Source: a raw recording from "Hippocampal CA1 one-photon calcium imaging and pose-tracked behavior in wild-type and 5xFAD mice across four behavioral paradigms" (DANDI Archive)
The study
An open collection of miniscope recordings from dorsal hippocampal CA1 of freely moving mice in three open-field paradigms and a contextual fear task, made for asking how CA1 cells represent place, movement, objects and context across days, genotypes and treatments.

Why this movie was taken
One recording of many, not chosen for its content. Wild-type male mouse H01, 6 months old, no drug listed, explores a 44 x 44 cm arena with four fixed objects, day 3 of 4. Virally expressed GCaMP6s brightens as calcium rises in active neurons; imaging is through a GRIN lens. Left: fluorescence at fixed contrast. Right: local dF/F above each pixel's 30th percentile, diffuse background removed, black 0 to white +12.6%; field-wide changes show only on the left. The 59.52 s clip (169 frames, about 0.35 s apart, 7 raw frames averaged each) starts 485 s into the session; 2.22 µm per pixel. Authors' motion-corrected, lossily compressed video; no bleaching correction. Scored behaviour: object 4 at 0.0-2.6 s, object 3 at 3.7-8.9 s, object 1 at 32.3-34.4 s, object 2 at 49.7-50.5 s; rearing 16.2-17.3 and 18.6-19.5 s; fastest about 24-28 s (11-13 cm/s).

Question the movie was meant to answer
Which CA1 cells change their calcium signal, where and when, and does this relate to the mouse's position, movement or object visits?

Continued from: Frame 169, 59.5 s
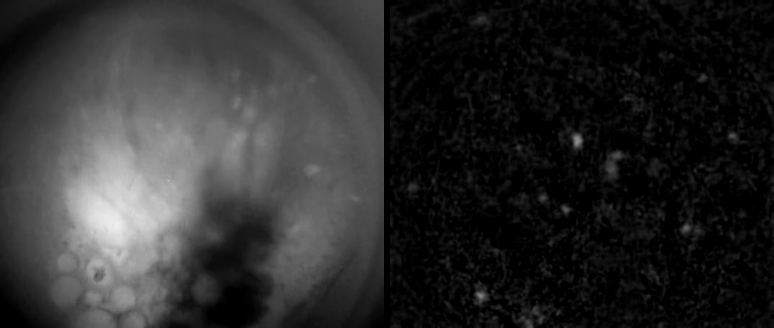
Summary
CA1 pyramidal cells fire sparsely when excitation from CA3 and entorhinal cortex overcomes local inhibition. Bursts admit calcium, and GCaMP6s brightens, then fades more slowly than the spiking. Over this minute, small sets of cells replaced one another every few seconds. Few were active at object 4 (0.0 s). New cells joined before object 3 contact and kept changing during it, with a lull near 7.8 s. Local groups took turns from 9.6 s, gathered at the first rear (17.0 s) and were nearly dark by 18.4 s, before the second. From 20.2 s activity rebuilt and kept turning over through the fastest running, from about 2 raised sites at 21.3 s to 18 at 27.6 s. A central and a far-right cell stayed active across object 1 contact. Another lull (about 39.7-41.5 s) ended when separated cells joined by 42.2 s. A far-left cell was intense just before and during the object 2 visit, and gone by 53.1 s. Activity was weaker at 59.5 s.

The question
Partly. The movie shows clearly which sites change and when: compare the different active sets at 0.0, 13.1, 26.9, 40.0 and 59.5 s. It does not establish what drives them.

Objects: contact did not start the rises at 2.5-3.2 s, 31.9 s or 48.9-49.2 s, because they preceded it. Strong firing also occurred with no object (13.5 s), and each object was visited once.

Movement: overall activity follows speed with a delay of about 2 s (r = 0.73 across 2 s bins), so movement probably raises how many cells fire. The link is weak in the same mouse on day 1 (r = 0.16 at that delay), so it is tentative, and it does not say which cells fire. The first rear coincided with a local group, but the population had already fallen silent before the second.

Position: only coarse zones are scored. The far-left cell was on more often by the wall than in the centre (72% and 35% of frames), but on day 1 a cell at the matching site showed no such preference (45% in the centre, 40% elsewhere). The exact path is not shown.

Fixed structures stay sharp and in place throughout, so focus shifts explain little of the turnover.

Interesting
1. Population lulls (7.8, 18.4-19.8 and 39.7-41.5 s) end in stepwise recruitment and fall in slow stretches (1-3 cm/s). They could mark changes in network state or inhibition. I am fairly sure they are real, since fixed structures stayed sharp, but not of their cause. Slowness is not sufficient: in another wild-type mouse moving at only 0-1 cm/s, cells kept firing and the active set still changed over seconds. Test: align many lulls with speed and hippocampal field potentials.

2. A few cells outlast their neighbours: the central cell from 24 to 39.7 s and the far-right cell from about 25 to 38 s, both through object 1 contact. This could be sustained spiking, an interneuron (the CAG promoter does not exclude them), or unusually slow calcium handling. Persistence is secure; cell type is a guess. Test: deconvolve traces, label interneurons and pair imaging with spike recording.

3. Adjacent sites often peak in succession, and some sites that look like one cell are two: the upper-right flares at 31, 34 and 36 s have different centres. Neighbours might share input with staggered timing, or signal may leak between overlapping cells. A two-photon study found no clustering of similarly tuned CA1 neighbours and warned of such bleed-through (PMC12933062), so local ordering is tentative. Test: extract sources, compare lags with shuffled data across sessions, and confirm by two-photon imaging.

